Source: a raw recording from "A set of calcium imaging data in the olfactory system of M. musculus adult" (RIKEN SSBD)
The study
In vivo two-photon GCaMP imaging in adult mice of olfactory sensory neurons, their axon terminals in bulb glomeruli, and mitral/tufted cells. The collection was made to compare activity during nasal airflow (natural breathing, artificial sniffing or continuous flow) and during odors at several dilutions.

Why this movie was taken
It is one trial of a series with 'Hex' (hexanoic acid or hexanal) at 1:100, under continuous airflow in place of sniff pulses; the series also has periodic-airflow trials. Odor, dilution and airflow are inferred from file labels, and the odor itself may be pulsed. The target is mitral/tufted cells in the olfactory bulb, with dendrites in glomeruli inferred; the GCaMP variant is not recorded. Both panels show the same 509 x 24 µm strip. Top, gray: fluorescence, lightly smoothed. Bottom: dF/F against the mean of 47-52 s, blurred by 4 µm: black no change, red to yellow to white increase, blue to cyan decrease. Detector offset is not subtracted. There are 207 frames, 0.106 s apart, each the mean of 3 scans, covering 47.0-68.8 s of a 76 s recording. Stimulus times are not recorded; onset near 54 s is inferred from other sampled trials of the series and may not hold here. Motion and bleaching are not corrected. The recording was not chosen for its content and may be uneventful.

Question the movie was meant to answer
Does fluorescence along the strip change around the inferred odor time under continuous airflow, and if so where, when and in which direction?

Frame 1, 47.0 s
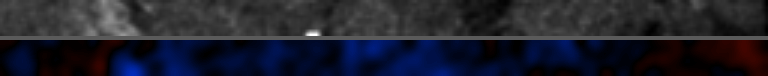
The strip crosses the olfactory bulb, where mitral and tufted cells pass odor information from nose to cortex. Each principal cell typically sends one apical dendrite into one glomerulus, where sensory axons sharing a receptor type release glutamate. Depolarization opens calcium channels in the dendritic tuft, and GCaMP reports that calcium; periglomerular and granule cells feed back inhibition, so an odor can raise calcium in some glomeruli and lower it in others. Natural sniffing delivers odor in pulses and, in other work, airflow alone can drive mechanosensitive sensory neurons. Steady flow takes that rhythm away, so this trial asks what the bulb does with hexanoic acid or hexanal without sniff timing.

The cells appear to be at rest. Resting GCaMP is dim and fairly even, as expected of interwoven dendrites. One brighter patch toward one end holds ring-like profiles roughly 12 µm across, probably labelled cell bodies with dim nuclei lying between glomeruli, perhaps with bright neuropil around them; darker gaps may be vessels or unlabelled cells. A tiny intense spot at the strip's edge could be an overfilled cell or debris. Calcium sits slightly below the baseline mean through much of the middle and slightly above it at the far end. This frame belongs to that baseline, so these weak differences probably reflect spontaneous activity, noise or small tissue movements, not odor.

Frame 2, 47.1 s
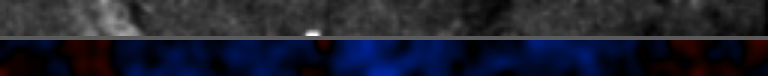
The mitral and tufted cell dendrites still appear to be at rest: no stretch of the strip shows the calcium rise expected if a glomerulus were being driven. Fluorescence in the middle stays slightly below the baseline mean in both frames, while the small patches within it rearrange. GCaMP signals usually take hundreds of milliseconds to decay, so patches that come and go within 0.1 s are more likely noise or movement than dendritic calcium. The strongest dip beside the brighter neuropil has largely faded, as a slight shift of that bright edge with pulse or breathing could produce.

The broad mid-strip dip has lasted across both frames, so it may be a slower component: low spontaneous activity shared by neighbouring tufts, or drift in focus or brightness. Two frames cannot separate these. Because the dip precedes the inferred odor time, it gives no evidence of odor-evoked inhibition.

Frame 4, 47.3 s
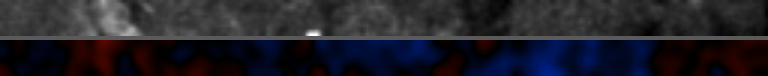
The mitral and tufted cells still give no sign of a driven glomerulus; what changes here is no larger than their ordinary baseline fluctuation. Fluorescence rose slightly along the end holding the bright patch and returned to near baseline in much of it within about 0.1 s, while the stretch beyond the dark gap nearly lost its dip and then regained it. These swings are only a few percent and single-frame, so noise or weak spontaneous calcium could produce them. The bright patch stays weakly above baseline, but with a small decrease beside it, a pairing that a sharp edge shifting slightly would produce.

The earlier note treated the mid-strip dip as one broad, lasting component; only its central part, next to the intense spot, persisted throughout. Sideways movement is too small there to explain it, under about 0.2 µm, so a lull in spontaneous input to a few tufts or slow focus drift are likelier. All of this precedes the inferred odor time.

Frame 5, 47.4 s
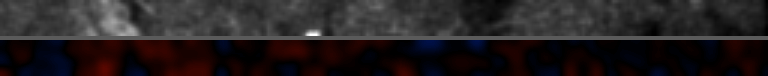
The mitral and tufted cells remain in their resting, pre-odor state. The mid-strip dip has almost vanished within 0.1 s, both beside the intense spot and beyond the dark gap, leaving small residues near that gap. The earlier idea that its central part might be a slow lull or focus drift now looks weaker, because neither would normally end so abruptly.

A synchronized burst of glutamate input could raise GCaMP this quickly, so speed alone does not rule out activity. But the signal only returns to about baseline, across a few hundred micrometers that should span several glomeruli, and no glomerulus-sized stretch stands out. The strip as a whole gained about 2% in the same step, so a shared brightness or focus fluctuation may contribute; sideways tissue movement is negligible in this stretch. Weak common input cannot be excluded. The bright patch stays slightly above baseline with almost no decrease left at its flank.

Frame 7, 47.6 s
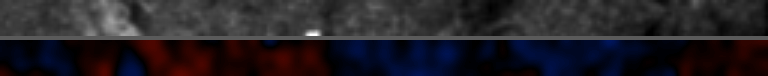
The mitral and tufted cells still appear to be at rest, but the mid-strip dip has partly returned, so its disappearance in the last note was only a brief interruption. Fluorescence fell a few percent below baseline from just past the intense spot to the dark gap, and again beyond it, mostly within the last 0.1 s. Changes this small and brief are hard to separate from noise.

The stretch between the bright patch and the intense spot rose slightly over the same 0.1 s. A brightness fluctuation shared by the whole strip would not give opposite signs, so it now looks less likely. Sideways movement is also a poor explanation away from the bright patch, because the mid-strip texture shifts by less than about 0.2 µm. Neighbouring glomeruli receiving different spontaneous input, or a local focus change, remain possible, but these weak changes have yet to hold steady. All of this precedes the inferred odor time.

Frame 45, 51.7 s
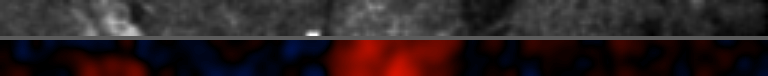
A group of mitral and tufted dendrites sharing one glomerulus has probably become active together, for the second time since the last note. GCaMP fluorescence rose along the whole stretch between the intense spot and the dark gap, from near or slightly below baseline to about 13% above it in about 0.3 s, with most of the rise in the last two frames. The same stretch had risen by about as much at 48.8-48.9 s and returned to baseline one frame later. It is roughly 90 µm long, about the width of a glomerulus, and the rise stops at both dim borders while neighbouring tissue stays near baseline. Its fine texture brightens in place and shifts sideways by less than 0.2 µm, so tissue movement is unlikely, though a local focus change is not excluded.

Shared glutamate input, amplified by coupling among sister cells, could produce such a step. It precedes the inferred odor time, so spontaneous or airflow-driven activity is likelier than odor, unless onset was earlier here. This group also fluctuates more than either end of the strip, with dips such as the one 0.6 s ago, so its small pre-odor swings may be activity too.

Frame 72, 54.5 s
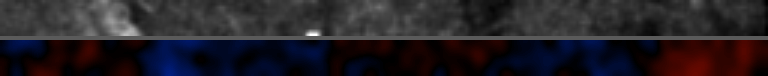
The glomerulus-sized group of dendrites that lit up at 51.7 s has gone quiet again. Its first rise lasted only about 0.3 s, and weaker rises recurred near 52.5 and 53.1 s before it settled close to baseline. A run of short transients confined to one group fits repeated brief spontaneous input, each followed by calcium extrusion, better than one slow decay or a focus shift.

A different group of dendrites may now be starting to respond. At the far end beyond the dark gap, a stretch of roughly 70 µm has gone from near baseline to clearly positive within the last 0.1 s. It falls close to the inferred odor time, but a single frame cannot separate odor-driven glutamate input from another spontaneous burst or movement.

Between the bright patch and the intense spot, fluorescence stays mostly below baseline, with fluctuating strength. Because this dip was present at 53.9 s, before the far-end rise, inhibition triggered by that rise cannot explain it; reduced spontaneous input, bleaching or drift could.

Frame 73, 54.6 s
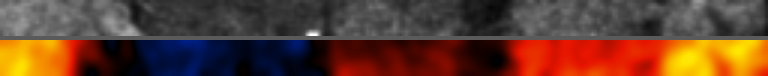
Several groups of mitral and tufted dendrites have become active almost together, probably the start of the odor response. Within 0.1 s, GCaMP fluorescence rose strongly at both ends of the strip and along about 100 µm just beyond the dark gap, and more weakly between the intense spot and that gap. The far end, which rose one frame earlier, is among the strongest, so its first step now looks like the leading edge of this response rather than an isolated fluctuation.

Hexanoic acid or hexanal at this dilution probably activates several receptor types, whose sensory axons release glutamate into different glomeruli. The response steps at sharp borders, as expected if each tuft group gets its own input. Tissue between the bright patch and the intense spot stays slightly below baseline, which argues against a shared brightness change. Its dip has not clearly deepened, so lateral inhibition is not yet evident. In a second continuous-flow trial of this strip the same groups rose about 0.1 s later on the trial clock, so a chance spontaneous burst is unlikely, although the stimulus time itself is not recorded.

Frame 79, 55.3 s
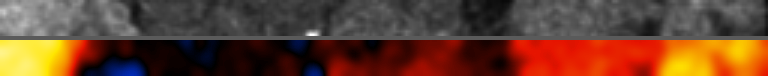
The mitral and tufted dendrites showed a brief, ordered burst of calcium and are now starting a second one. The outer end beside the bright patch and the far end led at 54.6 s; the two glomerulus-sized stretches flanking the dark gap followed about 0.1 s later, and most peaked near 54.8 s. The far end faded first, and calcium was falling everywhere by about 55.1 s. Now only the two leading ends have risen again, repeating the 54.6 s pattern about 0.64 s later.

Such staggered timing probably reflects differences in receptor affinity, odor access or local inhibition between glomeruli. The repeat suggests rhythmic drive, perhaps from odor pulses or breathing, despite the nominally continuous airflow, though one cycle cannot establish a rhythm. Texture brightens in place, arguing against movement.

Tissue before the intense spot rose only weakly, by about 10%, and peaked at 55.0 s when its neighbours were already fading. Delayed input is therefore likelier than out-of-focus light from them. Calcium signals in the strong groups fall largely within 0.3 s, fast enough to follow a rhythm of this period.

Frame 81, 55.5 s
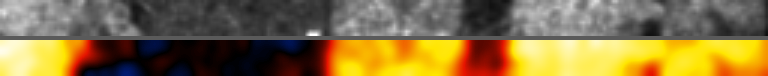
The mitral and tufted dendrites are repeating their first burst in the same order, which suggests that each glomerulus has its own reproducible delay. After the two ends led at 55.3 s, calcium climbed steeply on both sides of the dark gap within 0.1 s and kept rising. The far end has already levelled off or begun to fall while these followers still climb. Slower-recruited receptor input or stronger early inhibition could set such delays; random spontaneous bursts would be less likely to keep the order. The repeat strengthens the case for rhythmic drive. Pulsed odor now looks likelier than breathing: none of these groups showed a clear rhythm before the odor, whereas in periodic-airflow trials of this strip most of them pulse with each 0.6 s sniff in odor-free flow.

The tissue before the intense spot still sits near or slightly below baseline, so its tufts receive little effective input in this burst. Beside it, the outer end responds strongly up to the border of the bright patch, whose cell bodies stay nearly silent and probably take little part in this glomerulus's drive. The weak rise in the dark gap could be out-of-focus light from its active neighbours.

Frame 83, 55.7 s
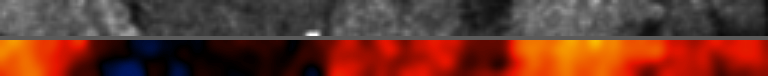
The mitral and tufted dendrites have ended their second burst. The groups on both sides of the dark gap, still climbing up to 55.5 s, reversed within one frame, and every responsive group then lost calcium signal over 0.2 s without returning to baseline. This peak follows the one near 54.8 s by about 0.63 s, matching the onset spacing within frame timing. Rhythmic drive is therefore better supported, with pulsed odor the likeliest source.

Glutamate input probably lapsed, letting pumps and exchangers clear calcium; feedback inhibition from periglomerular cells could also have cut the burst short. The group just beyond the gap stays strongest, but it started higher, so slower clearance need not be involved. Texture dims in place, which argues against movement.

The gap fades with its neighbours, at about a fifth of their amplitude, as out-of-focus light would. Tissue before the intense spot stays close to baseline, with no clear deepening during the burst, so lateral inhibition there remains unproven.

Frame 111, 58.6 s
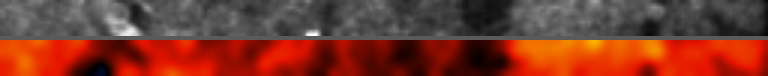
The mitral and tufted dendrites have kept bursting every 0.60 s for four seconds, but the groups are drifting apart: some adapt while another is being recruited. The stretch between the spot and the gap now peaks near 32%, a third of its first burst, and the one beyond the gap has fallen by almost half; the outer end has weakened by about 30%, while the far end has barely declined. Falling sensory drive or growing inhibition could cause this, differently in each glomerulus.

The two ends lead, peaking near 58.4 s; the groups flanking the dark gap follow about 0.1 s later. As these fade, the stretch between the bright patch and the intense spot rises, nearly half a cycle after the ends. Its rises have grown from about 8% at 56.9 s to about 24% now, so its tufts are recruited late within each cycle and progressively across cycles. In other work glutamate input to some glomeruli facilitates like this during repeated odor sampling, one reported case being hexanoic acid (PMC8059884); waning inhibition is an alternative.

The group between the spot and the gap falls to about baseline between bursts, while both ends and the stretch beyond the gap stay raised. Because the pre-odor fluctuations had no comparable rhythm, breathing is unlikely to pace these bursts and pulsed odor fits better.

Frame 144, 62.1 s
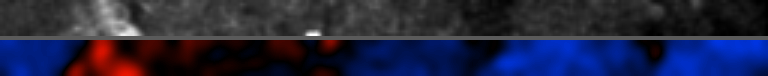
The mitral and tufted groups that were excited most strongly have swung to suppression, while the late-recruited stretch outlasted them. The last burst peaked near 60.2 s. Over the next half second both ends and the groups flanking the dark gap dropped below baseline, yet the stretch before the intense spot and the neighbouring bright patch climbed to their maximum, near 28%, at about 60.9 s, and then faded. The stretch is now back at baseline and the patch still slightly raised. Slowly declining glutamate input or release from inhibition when the strong groups fell silent could sustain this after-response.

The odor drive has probably ended. Suppression was deepest at the far end, about -22% near 61.3 s, and is now easing. The group between the spot and the gap dipped first, to -16% at 60.8 s, briefly regained baseline near 61.5 s and is low again. Such differences, along the borders of the earlier excitation, make uniform bleaching unlikely. Adapted sensory input, afterhyperpolarization or recurrent inhibition could cut ongoing activity; in other work suppressed calcium in these cells usually accompanies reduced glutamate input (PMC8059884).

A rounded profile about 12 µm wide at the border of the far end, probably a cell body, stays slightly raised while the dendrites around it are low. Focus change is a weak explanation, because another continuous-flow trial repeats the same after-response and suppression.

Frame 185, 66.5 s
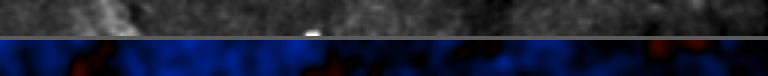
The mitral and tufted groups have largely come out of the suppression seen at 62.1 s and are back near their resting calcium level. GCaMP signal at the far end has climbed from its dip almost to baseline, and the stretch just beyond the dark gap has also largely recovered. Bleaching cannot reverse like this, so waning inhibition, recovery from afterhyperpolarization or restored tonic sensory input is likelier.

The group between the spot and the gap resumed its small irregular fluctuations early, with weak rises near 62.6, 63.2 and 64.4 s; at 63.2 s the stretch before the spot rose with it for about one frame. Both groups flanking the gap were weakly raised at 65.8-66.0 s, then slid to about baseline or slightly below over roughly 0.4 s. Neither end led with a burst, so this resembles weak spontaneous or airflow-driven activity more than the odor response.

Recovery is uneven: the outer end beside the bright patch remains mildly low, and the stretch before the intense spot, raised longest after the odor, has settled about 7% below baseline, through reduced input or perhaps slow bleaching. The bright patch has lost its excess signal. That decay accompanied the stretch beside it and recurs in another continuous-flow trial, so fading activity explains it better than a focus shift.

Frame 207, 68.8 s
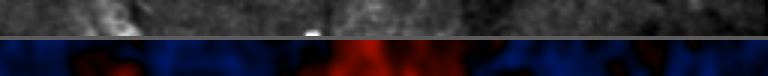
One group of mitral and tufted dendrites has become weakly active on its own, after the odor response. Between the intense spot and the dark gap, GCaMP signal was below baseline at 68.2 s, turned positive by 68.6 s and kept building to about 9% at the last frame, a tenth of this group's first odor burst. It stops at the same borders as the pre-odor events at 48.8 and 51.7 s. That recurrence, with texture brightening in place, favours shared input to one glomerulus over a focus shift. A dip preceded this rise, but this group fluctuates constantly and similar rises near 52.5 and 53.1 s had no clear dip before them, so rebound from inhibition is weakly supported.

The group just beyond the gap shows nothing beyond its ordinary variation. During the odor bursts these two climbed almost together behind the ends; now one rises without the other and neither end leads. Spontaneous or airflow-driven input is therefore likelier than renewed odor drive; in periodic-airflow trials this same group follows each sniff without odor, so it is sensitive to airflow.

The far end and the stretch before the spot remain slightly below baseline, so recovery there is incomplete or slow bleaching contributes.

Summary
Mitral and tufted cells receive glutamate from sensory axons in glomeruli, and GCaMP reports the calcium entering their dendrites. From 47.0 s these dendrites showed only weak fluctuations, apart from one glomerulus-sized group, between the intense spot and the dark gap, that rose briefly alone at 48.8 and 51.7 s. From about 54.5 s several groups joined a strong response of ten bursts, 0.60 s apart, the last peaking near 60.2 s. Both ends led and the groups flanking the gap followed about 0.1 s later. First-burst peaks reached about 80-125%; the group between spot and gap then lost more than half its amplitude and the one beyond the gap almost half, while the far end barely declined. The stretch before the spot was recruited instead, growing from 8% at 56.9 s to 24% at 58.6 s, nearly half a cycle behind the ends. When the bursts stopped, the strong responders fell below baseline, to about -22% at the far end near 61.3 s, while that late stretch and the neighbouring bright patch peaked near 28% at 60.9 s before fading. Most groups had largely recovered by 66.5 s, and the lone group rose weakly again by 68.8 s.

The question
Yes. Calcium signal rises from 54.5-54.6 s, close to the inferred odor time, most strongly at both ends and beyond the dark gap, then between spot and gap, and latest and most weakly before the spot. Decreases come mainly after 60.6 s, in the groups that had been excited most. A second continuous-flow trial repeats the bursts, late recruitment and suppression about 0.1 s later on the trial clock, whereas pre-odor fluctuations do not repeat; this and the sharp regional borders favour odor drive over movement, focus or bleaching. Stimulus times and an odor-free control are still missing. In the two periodic-airflow trials most groups already pulse at 1.67 Hz before odor; here they do not, so continuous flow removes the sniff rhythm from the baseline. Whether steady flow adds a constant drive cannot be told without a no-flow period.

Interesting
First, the response repeats at 1.67 Hz under continuous airflow, with group-specific delays. The rhythm starts and stops with the response and is not evident before or after it, so breathing or a sniff pump is unlikely and odor delivered in 0.6 s pulses is the best guess; in other work these cells follow odor pulses at 2 Hz and above (PMC9145232). I am confident of the rhythm and order, and fairly confident of pulsed odor. Recording odor concentration at the nose, or giving an unpulsed odor, would settle it.

Second, the same odor makes some glomeruli adapt and another facilitate and outlast it. In other work glutamate input itself adapts, facilitates or is suppressed in different glomeruli (PMC8059884), so much of this may arise at the sensory axons; external tufted cells or waning inhibition could add to it. The pattern is clear and repeats in a second trial; the mechanism is a guess. Imaging glutamate or axon terminals alongside the tufts, and blocking GABA receptors, would test it.

Third, the suppression may reflect lost sensory drive. In the periodic trials both ends almost stop following the sniffs for about a second after the odor, although airflow presumably continues, while the lone group keeps following them. Adapted sensory neurons would explain this, as would local inhibition. Confidence is moderate. Longer odor pulses and axon imaging would separate them.

